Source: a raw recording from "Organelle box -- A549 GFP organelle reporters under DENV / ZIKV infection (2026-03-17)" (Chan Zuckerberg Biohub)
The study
Live A549 human lung adenocarcinoma cells, each well carrying one GFP-tagged organelle marker, are imaged every 6 h on a spinning-disk confocal, uninfected or after addition of dengue or Zika virus.

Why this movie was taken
It is one of 9 dengue fields (well C4) with this marker, collected alongside 17 uninfected fields (wells A4, B4) for comparison; it was not chosen for what it shows. Left: GFP-tagged SLC3A2, a plasma membrane marker, as a maximum projection that may not span the whole cell depth, at gamma 0.7 and fixed contrast; the brightest parts can saturate. Right: label-free phase, one plane, so the panels need not show the same depth. There are 5 frames, at 0, 6, 12, 18 and 24 h after the first; 0.353 µm per pixel. Filming began a few hours after virus was added (exact delay and dose not given). No channel reports which cells are infected. Cells can move, divide or detach unseen between frames. Bleaching, drift and focus are uncorrected. Fields of one well may overlap and are not independent replicates.

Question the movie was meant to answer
Do the SLC3A2 signal, cell shape or cell number change over 24 h in a dengue-treated well, and do any changes differ from those in uninfected wells?

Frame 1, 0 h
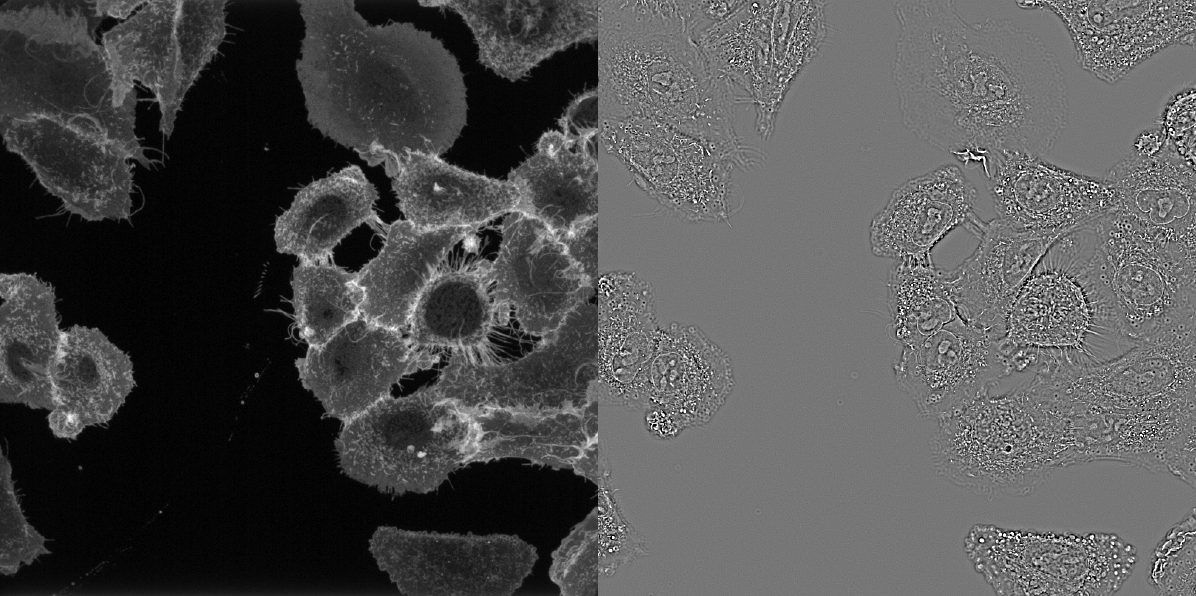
SLC3A2 (CD98hc) is a single-pass glycoprotein that carries amino-acid transporters such as LAT1 to the cell surface and binds β1 integrins, so here it outlines the membrane these A549 cells use to feed, adhere and move. Dengue enters by endocytosis and, in other work, replicates and assembles on ER membranes, so any surface change would probably be indirect, through altered protein synthesis and trafficking, stress or loss of adhesion. The series asks whether such changes appear over 24 h.

At this first time point, a few hours after virus addition, most cells are spread and attached. SLC3A2 picks out short surface streaks, probably microvilli or small ruffles, and fine filopodia or retraction fibres at free edges. It is brightest where neighbours meet, partly because two membranes overlap there. Faint rows of dots and streaks on bare substrate are probably membrane left by a cell that moved away. Cells already differ: one large, flat cell has a smoother, dimmer surface, while a compact cell within the cluster is ringed by radiating fibres, as if it has pulled in its margins, perhaps before division or under stress. A flat cell at the bottom is fringed with small round knobs, refractile in phase and each ringed by SLC3A2, so they are membrane blebs, where the surface has lifted off its actin cortex. Nothing here identifies infected cells, so this variety is the baseline, not evidence of a viral effect.

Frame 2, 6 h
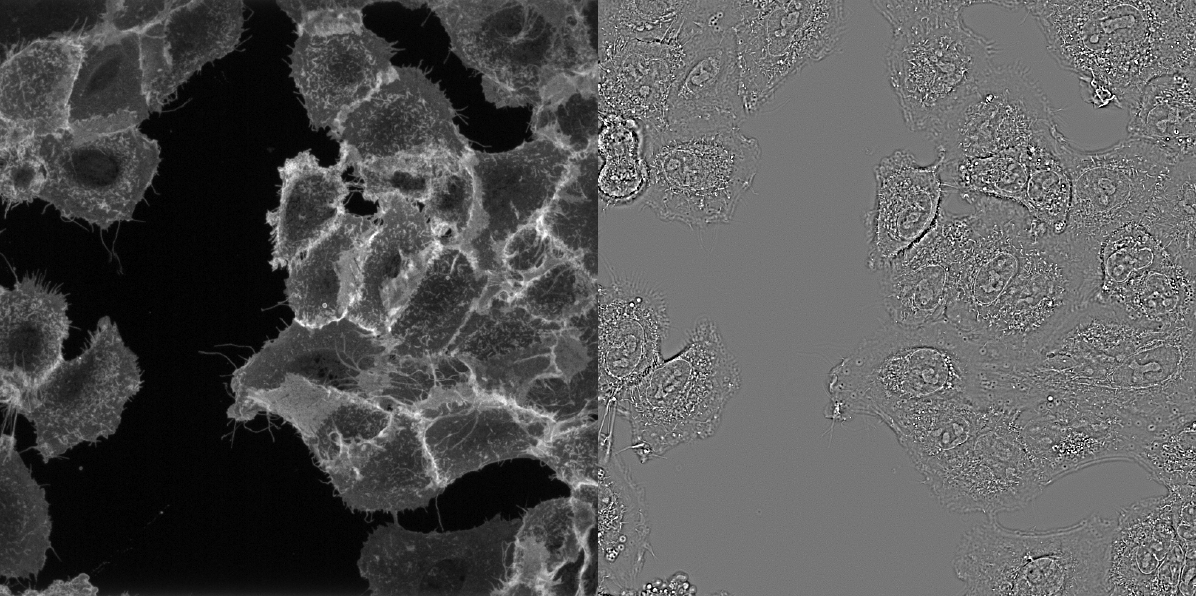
The cells stay motile and adherent over these 6 h, and the main cluster has rearranged, packed more tightly and spread outward; bare substrate fell from about 46% to 35% of the field. Several gaps between neighbours have closed, and cells now extend lamellae over or under one another. The smooth, evenly brighter SLC3A2 sheets at these borders probably reflect stacked membranes rather than more protein per membrane. At the cluster's free edge, cells have pushed a tapered margin roughly 25 µm onto substrate that was bare before. The long fibres fanning from it are therefore either exploring filopodia or tethers from a brief pull-back after a larger advance. The membrane trails that lay just ahead of this edge are gone, covered, collected or detached, while one farther from the cluster persists.

The compact, fibre-ringed cell is gone. Spread cells with closely spaced nuclei occupy its place, which fits division and respreading, though 6 h is too long to exclude simple flattening or migration. A rounded, two-lobed body in the opposite colony resembles a cell late in division, suggesting that some cells still cycle. The flat cell at the bottom, if it is the same one, has lost its blebs and spread, so its blebbing was reversible; another cell at the field's lower edge now carries large ones. SLC3A2 remains at the surface on microvilli and borders, with no obvious internal build-up or widespread detachment. Nothing here is clearly viral; uninfected A549 cells also crawl, overlap and divide.

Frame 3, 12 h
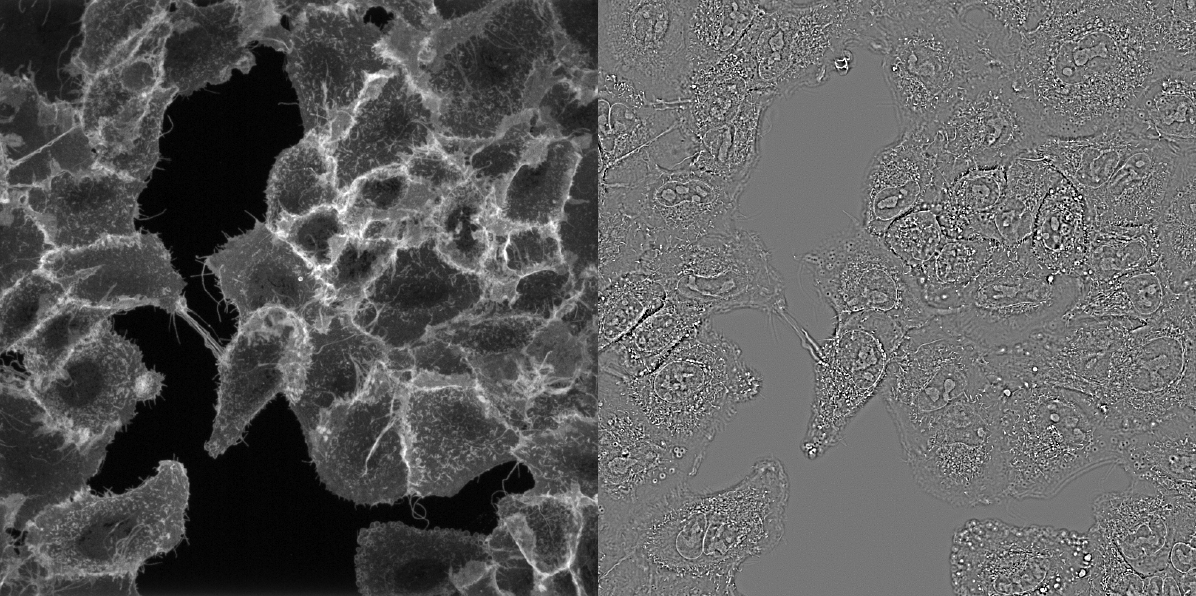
The cells are spreading and crawling into the bare space, and both colonies now cover more ground, the left one most obviously. More cell bodies fill the field, through migration, division or both. A tapered cell overlaps the right colony's edge and is joined to a cell across the gap by a bundle of parallel SLC3A2-positive strands. These are probably membrane drawn out as two touching cells separated, although protrusions meeting across the gap would look the same.

The two-lobed body is no longer visible and flattened cells lie around its former position, consistent with finished division. One left-colony cell bears a bright, spiky knob at its free edge, perhaps a thick protrusion or bleb.

The flat cell at the bottom again has many round, refractile bodies along its margins, as at 0 h and unlike 6 h. SLC3A2 rings them, each about 2 µm across, and they bulge beyond the cell outline, so most are plasma-membrane blebs rather than lipid droplets or vacuoles. If this is one cell, it blebs, smooths and blebs again, a sign of changing cortical tension or adhesion rather than steady decline. In the right cluster, several compact cells have sharp phase outlines, and one shows ragged dark patches inside its SLC3A2 outline; such cells are probably thick, with a roof lying above the imaged depth. Elsewhere SLC3A2 stays at the surface, with no widespread rounding or loss, so no viral effect can be assigned.

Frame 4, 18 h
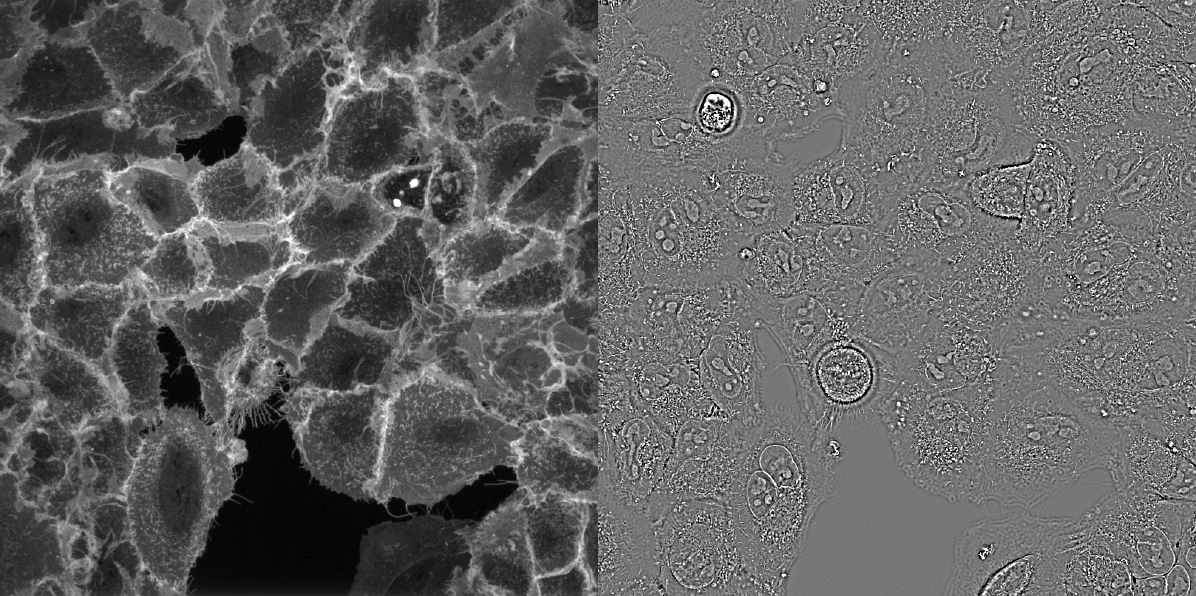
The two colonies have merged into a nearly continuous sheet, leaving only a few pockets of bare substrate, about 7% of the field. Migration, spreading and probably division closed the gap, and SLC3A2-rich borders and overlapping lamellae now cross where the strand bundle stood.

A cell beside the remaining gap has rounded up, with a bright halo in phase and a fan of SLC3A2-positive retraction fibres. This fits mitotic rounding, in which a cell keeps tethers to its old footprint, although early detachment could look similar. A smaller, dense, refractile body in the upper left colony is more likely a dying cell.

In the upper right cluster, two sharply outlined cells share a straight border, and both look dark inside a bright SLC3A2 rim; one holds two intense spots and a fainter one. The dark centres need not mean lost surface protein, because the compact, fibre-ringed cell at 0 h had a centre about as dark; thick cells whose roof lies above the imaged depth would look this way. The spots could be internalised or aggregated protein, or engulfed debris, in a stressed or perhaps infected cell, but only one cell has them. The blebs at the bottom flat cell's margin are gone again, so they are transient or that cell moved. Most cells look healthy, giving no sign of a field-wide viral effect.

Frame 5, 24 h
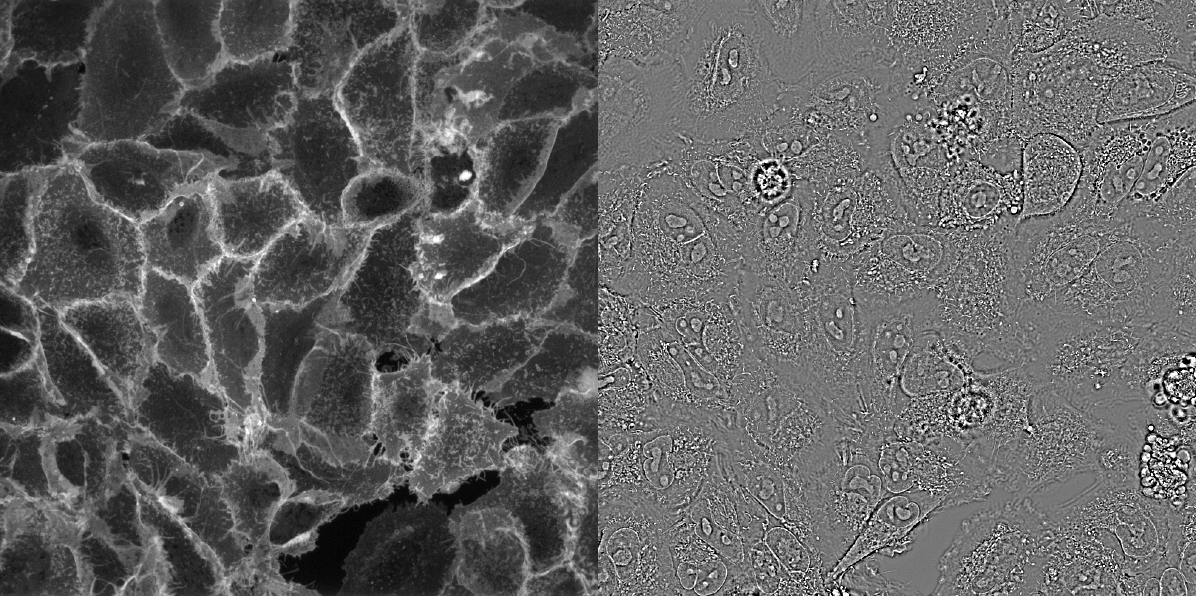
The sheet is still filling in, with bare substrate down to about 2% of the field, but more dying or dead cells now lie on or in it. Neighbours have pushed into the remaining gap and narrowed it. The rounded cell beside it has been replaced by elongated, flattened cells next to a tuft of SLC3A2-positive fibres, which favours completed division over death, although detachment remains possible.

Several clumps of refractile, blebbed bodies now show in phase, including two large ones at the right edge, against one conspicuous body at 18 h. They resemble apoptotic remnants, and most lack a sharp SLC3A2 outline, perhaps because they sit above the imaged depth. Small holes have opened between cells nearby. Where the two dark-centred cells met, a D-shaped cell now holds one intense spot, and an oval cell beside it has a dark centre without spots. Which, if either, is the earlier spot-bearing cell cannot be told, because by position the spot now lies where its partner was. A neighbour carries bright surface or internal patches.

Dengue can kill A549 cells, but in one study virus output peaked by 24 h and death became prominent only at about 48 h (PMC3817122), so these deaths would be early for a direct viral effect; crowding and ordinary turnover also produce debris. Most cells keep SLC3A2 on borders and microvilli, so a viral effect needs the uninfected fields.

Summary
SLC3A2 (CD98hc) partners amino-acid transporters and β1 integrins at the surface, so its signal traces the membrane A549 cells use for feeding, adhesion and crawling. At 0 h the cells formed separate islands, with SLC3A2 on microvilli or ruffles, fine fibres and contacts. By 6 h the main cluster had packed more tightly, neighbours overlapped, and a tapered margin had advanced onto bare substrate. By 12 h both colonies had spread toward each other and were joined by membrane strands; by 18 h they had merged into a nearly continuous sheet. Migration, spreading and probably division drove this, and bare substrate fell from about 46% to 2% of the field. The two-lobed body at 6 h and the rounded, tethered cell at 18 h, both later replaced by flat cells, support continued cycling without proving it. By 24 h only a reduced gap and small holes remained, while several clumps of probably apoptotic bodies lay on or in the sheet. Most cells still looked attached and kept SLC3A2 at their borders. Dengue probably reached some of them, but nothing shows which.

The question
The movie answers partly. Visible nuclei roughly doubled by 18 h (about 23 to 48, counted by eye) and did not fall by 24 h; cells changed from isolated, fringed shapes to a packed sheet with straighter borders. SLC3A2 stayed mainly at the surface in every frame. Its borders became more extensive as contacts formed, but overlapping membranes, saturation and focus prevent a claim about protein amount. The exceptions were dark-centred cells, one with bright spots (18 and 24 h), and more dead-looking bodies (24 h).

Three uninfected fields did much the same: they filled in (bare area 42–66% falling to 5–27%) and had rounded cells, SLC3A2-ringed blebs and sharply edged dark patches. Mean SLC3A2 signal over cell-covered area changed by −4 to +10% over 24 h in this and two other dengue fields and by +8 to +47% in the uninfected ones; the ranges meet and starting levels differ, so no clear effect follows. Large refractile clumps at 24 h numbered three, two and one in the dengue fields and none, none and one in the uninfected ones, but one uninfected field had a large blebbing mass at 18 h. This hints at more death with virus without establishing it: the dengue fields share one well, and there is no infection marker.

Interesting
1. One of two adjoining dark-centred cells holds intense SLC3A2 spots at 18 h, and a cell in the same place holds one at 24 h. The spots could be endocytosed or aggregated protein, or engulfed debris. The spots are clear; their cause and the cell's identity over time are uncertain, and the dark centres may only be thick cells whose roof lies above the projection. Lysosome and dengue NS3 staining, with full-height z-stacks and imaging every few minutes, would test this.

2. A flat, SLC3A2-dim cell at the bottom is fringed with round bodies at 0 and 12 h, but few or none at 6 and 18 h. SLC3A2 rings them, each about 2 µm across, so they are most likely plasma-membrane blebs; similar ones occur in an uninfected field, so they need no viral cause. That they are membrane-bound is clear; that one cell blebs repeatedly is moderately likely. Imaging every minute with an F-actin marker would show whether they inflate and retract.

3. Dots and streaks of SLC3A2 lie on bare substrate at 0 h, probably left by migrating cells as retraction fibres or migrasomes. By 6 h the trails nearest the advancing cluster are gone while a farther one persists, so cells may collect or cover them. Moderate confidence. Frequent imaging with tetraspanin-4 labelling would show their origin, and viral antigen staining whether they carry dengue.

